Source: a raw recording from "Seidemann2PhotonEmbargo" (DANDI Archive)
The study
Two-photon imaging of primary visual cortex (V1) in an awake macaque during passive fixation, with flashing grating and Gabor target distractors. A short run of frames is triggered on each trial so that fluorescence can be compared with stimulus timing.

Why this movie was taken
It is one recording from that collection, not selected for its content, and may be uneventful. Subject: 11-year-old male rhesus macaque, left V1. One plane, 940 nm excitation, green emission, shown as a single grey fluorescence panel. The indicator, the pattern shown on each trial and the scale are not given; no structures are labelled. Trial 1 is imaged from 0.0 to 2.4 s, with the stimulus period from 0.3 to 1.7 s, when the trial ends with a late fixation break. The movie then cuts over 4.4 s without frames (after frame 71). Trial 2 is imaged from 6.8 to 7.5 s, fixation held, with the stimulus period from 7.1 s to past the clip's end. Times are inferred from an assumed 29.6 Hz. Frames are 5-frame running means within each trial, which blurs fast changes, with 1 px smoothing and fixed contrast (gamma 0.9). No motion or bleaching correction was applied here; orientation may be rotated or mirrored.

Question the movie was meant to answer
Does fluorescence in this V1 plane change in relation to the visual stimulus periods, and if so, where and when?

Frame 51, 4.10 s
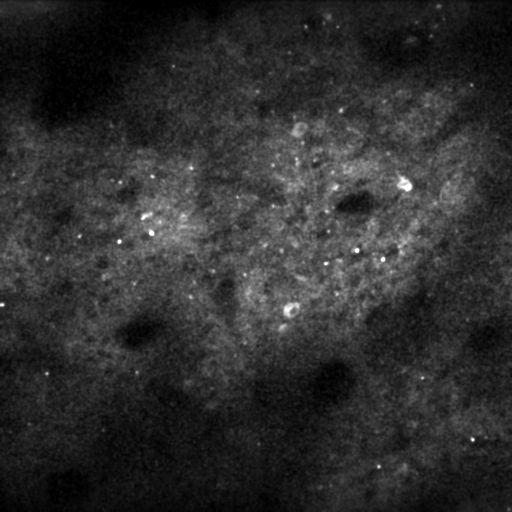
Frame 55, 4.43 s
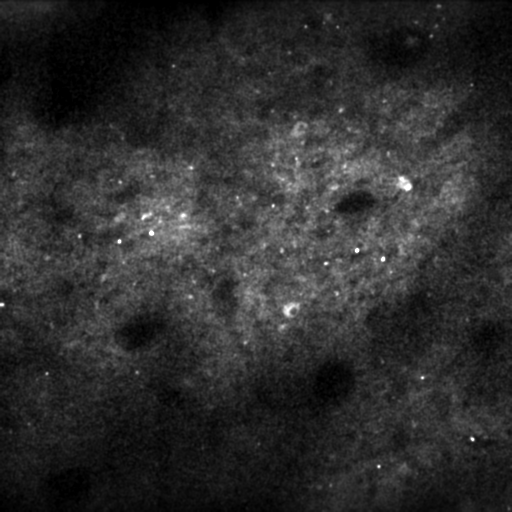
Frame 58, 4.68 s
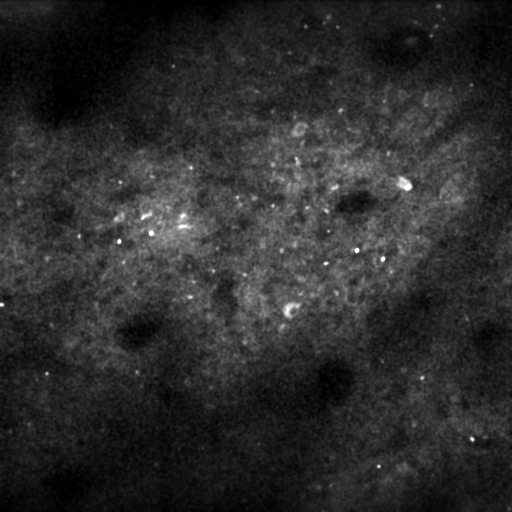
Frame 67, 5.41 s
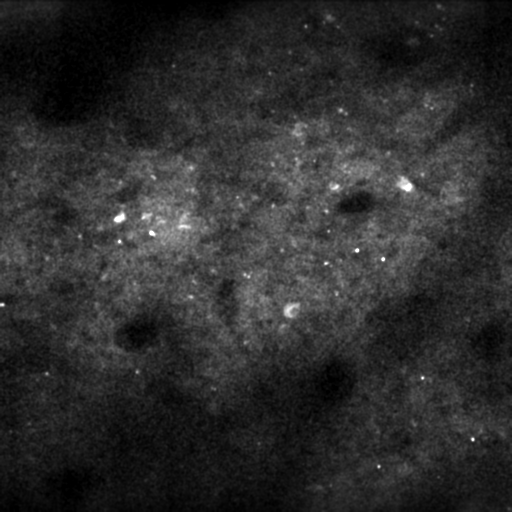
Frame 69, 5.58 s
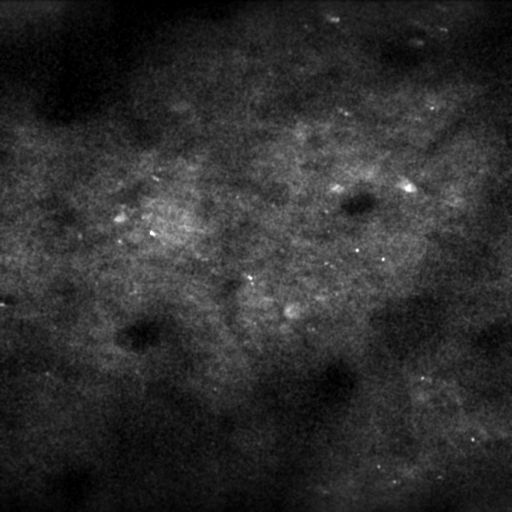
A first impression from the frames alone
A different set of processes switches on after stimulus offset as the first region dims. Seen: the horizontal process brightens sharply by about frames 58-62, and the body at the cluster's outer edge climbs to nearly three times its earlier brightness by about frames 63-64. The surrounding neuropil gains about 10%, while nearby compact points do not rise. Both are dim again at trial 2's start, at nearly the same depth. Inference: an off-response or rebound, possibly in a domain with the opposite preference, or activity linked to the eye movement that broke fixation. Offset and fixation break are placed at about the same time, so this trial cannot separate them. The later tissue jerk hides the natural decay.

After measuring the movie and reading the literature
Two V1 structures brighten near stimulus end
In one trial in an awake monkey's visual cortex, two small structures and the tissue around them brightened strongly within about half a second after the stimulus ended and the monkey broke fixation, but one trial cannot tell whether either event caused it.

What would settle the cause cannot be run here: there is one offset, it coincides with a fixation break, and no eye trace, stimulus identity, z-stack or other movie is available. What follows is one event, two structures, one trial.

The event is real in the pixels. In the left-hand patch a compact body on the outer edge rises from about 475 to at least 1103 raw units by frame 65, and a short forked process rises from 695 to at least 1134 by frame 62. Both are clipped, so these are lower limits. Compared with all other usable frames, frames 52-66 contain three such brightenings: these two and a right-hand body. The same test finds none in the quiet windows 1-15 and 26-40, and eight elsewhere in the field during the first stimulus response. Left neuropil gains 12-14%, while the right-hand patch falls back from its second peak at frame 48.

A focus change is unlikely. Seventy-one reference spots keep a median of 1.00 at frames 59-66; none exceeds 1.6, and the seven above 1.4 are no more than other windows give. The same spots collapse in the later jerk, so the test can see a shift. Trial 2 matches the plane with both structures dark. That the signal is calcium is inferred; the indicator is unnamed. The five-frame mean cannot create these rises, but it blurs onset.

Timing is suggestive only. The edge body starts at about raw frame 57-58, roughly 0.2-0.25 s after the nominal end, close to the delay of onset responses. The horizontal process does not: it starts at about raw 61, roughly 0.34 s after, and any earlier step is within noise. Most of both rises is late, as input after an eye movement might be. The central patch and right-hand body begin rising too early to be offset responses. The late activity is therefore a staggered series, and a differently tuned response to the last flash, or chance, remains possible. An opposite-preference domain is untested.

The first reader's observation stands, with two corrections: the gain is at least 2.4-fold, and only the edge body's decay is hidden by the jerk.

No paper accompanies the record. The nearest opened work is late V1 reactivation after grating flashes in mouse (PMC4537103); saccade-related V1 signals (PMC6340263) and segregated ON and OFF cell groups (PMC8055908) are known in macaque. What is left is one more instance. Completed trials aligned to offset, and broken trials aligned to the eye movement, would decide.

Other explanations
1. Post-saccadic visual input or eye-movement modulation (part of the 45%). For: recorded fixation break; most of the rise is late (about 0.34 s or more). Against: no eye trace. About 30%.

2. True off-response or rebound (part of the 45%). For: edge body's first step at about 0.2-0.25 s. Against: horizontal process lacks that step; staggered peaks; no second offset. About 15%.

3. Delayed or differently tuned response to the last flash. For: the right patch responds twice in the period (half-rise frames 15 and 44), and groups peak in sequence at 48, 54, 63. Against: flash schedule not given; period recorded as ending at 1.7 s. About 25%.

4. Spontaneous sparse activity falling here by chance. For: single event; a few spots also peak at frames 1, 5, 10, 36; the structures are not synchronous. Against: neuropil rises in the same patch; 0 blobs in the undriven windows 1-15 and 26-40. About 15%.

5. Axial shift. Against: spots unchanged in the median until frame 67, then x0.76 and x0.32, which shows that the test detects a shift; trial 2 matches the plane with targets dark. For: no z-stack; a small local tilt is not excluded. About 13%.

6. Projection, averaging, excerpting or display. Single plane, so no projection. A 5-frame mean within each trial cannot create a rise over 10 frames, but moves apparent onset up to 4 frames early and mixes the jerk into frame 67 onward. Clipping understates peaks. The excerpt hides natural decay and leaves one offset only. About 2%.

Opposite-preference domain: untested, no orientation known; trial 2 shows other areas (lower-left already raised, top rising), not an alternation.

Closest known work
Nearest opened: PMC4537103 (passages). Mouse V1: a grating flash evokes an early response and a late reactivation starting hundreds of ms later and lasting about 2 s; patch clamp, Fura-2 imaging, human EEG. Same: delayed V1 activity after a patterned stimulus. Differs: species and indicator; there the flash-activated neurons are preferentially reactivated, here other structures come on. LEFT AS NEW: only this instance, 2 structures in 1 macaque trial.

PMC4956408 (passages): macaque V1 widefield GCaMP6f, fixation task, gratings flashed at 4 Hz, response on each cycle. Differs: widefield; no cellular post-offset event in passages read.

PMC6340263 (passages): saccade-related LFP in macaque V1; cites multiunit suppression during saccades and increase after fixation begins, in darkness. Same: an eye-movement source. Differs: electrical.

PMC8055908 (passages): macaque V1 two-photon; +S (ON) and -S (OFF) cell groups segregated. Differs: colour stimuli, not grating offset.

PMC8211867 (passages): macaque motor cortex dendrites; argues against motion because only sparse features change. Same reasoning as here.

Not opened, abstract openings only: PMC7000673, PMC5953536, PMC10990486, PMC13148820.

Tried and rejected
- Axial drift: unlikely, from 71 reference spots and plane similarity; not formally excluded.
- Lateral motion: registered and unregistered traces agree; the 2 px shift at frames 22-27 gave no rise.
- Saturation as a false signal: clips peaks only.
- A shared first step in both structures (stated in my first version): withdrawn for the horizontal process, where it does not exceed noise.
- Only two events in the field (first version): narrowed to 2 of 3 when compared with all other frames.
- 'Jerk hides the natural decay': true only for the edge body.
- Travelling wave right to left: three groups (about 48, 54, 63) with an abrupt border near x=220, probably where two-bump traces switch maximum; a continuous wave is not shown.
- Some ROI positions in a check were misplaced, corrected; a script error in a check lost the spot test, run in a check.

